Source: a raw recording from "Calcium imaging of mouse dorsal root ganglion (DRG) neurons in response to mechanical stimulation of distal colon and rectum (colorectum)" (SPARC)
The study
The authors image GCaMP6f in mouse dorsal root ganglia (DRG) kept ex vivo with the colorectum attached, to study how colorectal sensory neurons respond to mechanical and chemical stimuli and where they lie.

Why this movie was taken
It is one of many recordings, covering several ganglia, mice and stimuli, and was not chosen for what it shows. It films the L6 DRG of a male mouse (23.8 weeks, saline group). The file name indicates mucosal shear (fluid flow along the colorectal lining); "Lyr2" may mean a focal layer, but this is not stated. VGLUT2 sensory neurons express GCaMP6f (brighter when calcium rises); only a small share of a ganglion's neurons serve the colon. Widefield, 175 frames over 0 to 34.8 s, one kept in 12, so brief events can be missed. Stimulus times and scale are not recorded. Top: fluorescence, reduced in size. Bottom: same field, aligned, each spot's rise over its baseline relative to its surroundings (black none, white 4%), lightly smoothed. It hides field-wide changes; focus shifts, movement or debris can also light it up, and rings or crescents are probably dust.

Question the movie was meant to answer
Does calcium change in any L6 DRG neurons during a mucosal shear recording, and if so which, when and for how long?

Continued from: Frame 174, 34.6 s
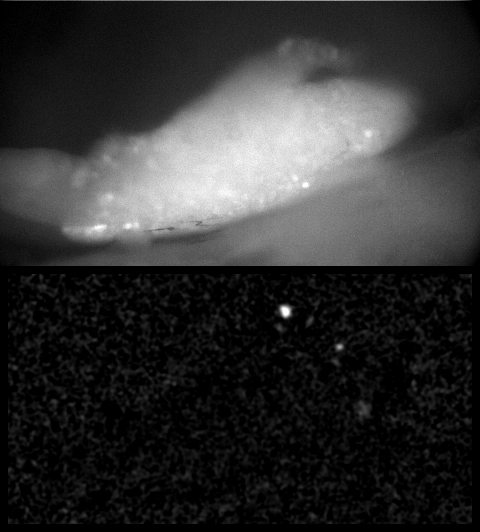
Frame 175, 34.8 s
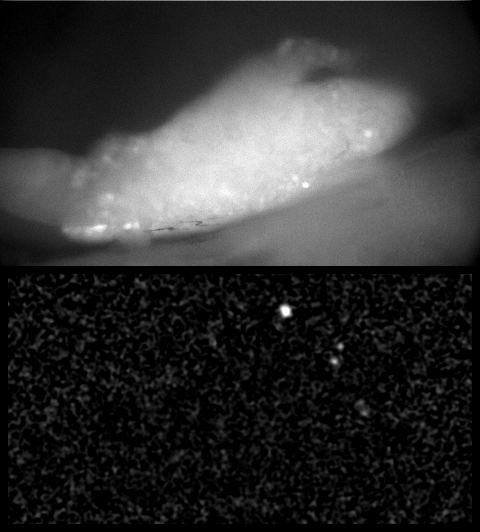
The lobe neuron beyond the notch still holds its calcium high as the recording ends, so its response has lasted about two seconds and its recovery is not seen. The small cell beside the former leader regains signal within 0.2 s, while the cell nearest the notch changes little. GCaMP6f can rise this fast after a few spikes, but the gain rests on the final frame, where noise is also stronger. The last trace at the lobe's base is lost in the background, and most of the ganglion shows only noise.

Across the recording, a few somata near the notch repeatedly gain and lose calcium, from about a second to many seconds, while most of the ganglion stays quiet. Resting somata hold steady contrast throughout, so these changes are mostly real calcium signals. The neurons that rose within two seconds of the tug at 5.8 s are the best candidates for a stimulus response. The cells raised at the start were active before that tug, and several of them return late, which looks more like ongoing firing. Without recorded stimulus times, none can be firmly assigned to shear.

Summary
L6 sensory neurons carry spikes from their peripheral endings past the ganglion. Spikes that invade a soma open its calcium channels, GCaMP6f brightens, and pumps then clear the calcium. Most of this ganglion stays near baseline while signals rise and fall in a small set of somata near the notch.

Four cells beside the notch and a lower-margin neuron are already raised at 0.0 s; the lower-margin cell fades by about 5 s. At 5.8 s the whole ganglion is tugged by well under a soma's width, then slides back over about six seconds. Several neurons gain calcium within two seconds of that tug as the earlier group falls quiet. Two of the strongest, one on the blunt-end side and one below the former leader, are down again by about 10.4 s. A third stays high, apart from a trough near 10.2 s and brief dips, from about 8 s to 18.8 s and is gone by 20.6 s. From about 20 s several cells, including members of the first group, give short signals of a second or so. A neuron in the lobe beyond the notch climbs from 32.8 s and remains high at 34.8 s. Bright resting somata keep steady contrast throughout, so focus explains little of this.

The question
Yes, calcium changes in a few L6 neurons, mostly near the notch. The clearest are the blunt-end-side neuron (about 6 to 10 s), the compact cell below the former leader (about 7 to 10 s), the sustained neuron (about 8 to 18.8 s, intermittent from 23 to 28 s) and the lobe neuron (32.8 s to the end, recovery unseen). Their fluorescence changes by roughly 9 to 17%, while resting somata vary by about 1 to 2%. The lower-margin neuron's decline is also real. Short signals after 20 s fit single spikes or brief bursts, which in this kind of preparation recover within 1 to 2 s (PMC6513768).

Shear is a plausible cause for the cells that rise after 5.8 s, but it is not proven. Two other shear recordings of this ganglion shift at about 5 to 5.6 s, and in one of them cells at two of the same sites brighten just afterwards, so flow probably starts near the tug. Stimulus times are missing, however, and stretch of the nerve could evoke the same spikes. Several of these sites also respond in a recording probably made during colorectal distension, which suggests colorectal afferents without tracing to confirm it.

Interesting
1. The tug seems to exchange one active set of notch neurons for another. The first set could be firing spontaneously and be silenced or merely stop by chance, while the second answers flow or nerve stretch. The early cells stay quiet after the ganglion has returned, so position alone does not explain it. Confidence is moderate that the exchange is real, low on its cause. Repeated flow steps with recorded timing, and a matched pull on the nerve without flow, would separate these.

2. One neuron farther from the blunt end fires for about a second after the tug at 5.8 s and again after a much smaller shift at 27.6 s, with another episode near 11 s. It may be an afferent sensitive to flow starting and stopping, beside a sustained neuron that holds calcium for about ten seconds. They could be rapidly and slowly adapting afferents, or differ in calcium clearance. Confidence is low to moderate. Timed flow with simultaneous spike recording would tell.

3. Active neurons cluster near the notch. They could share a peripheral target, be coupled through satellite glia, or simply lie in the focal plane. In earlier recordings of this type, mucosal and muscular-mucosal afferents were widespread in L6 and only high-threshold muscular afferents clustered, toward the caudal part (PMC6513768). Confidence in a biological cause is low. Retrograde tracing from the colorectum and mapping at every depth would test it.

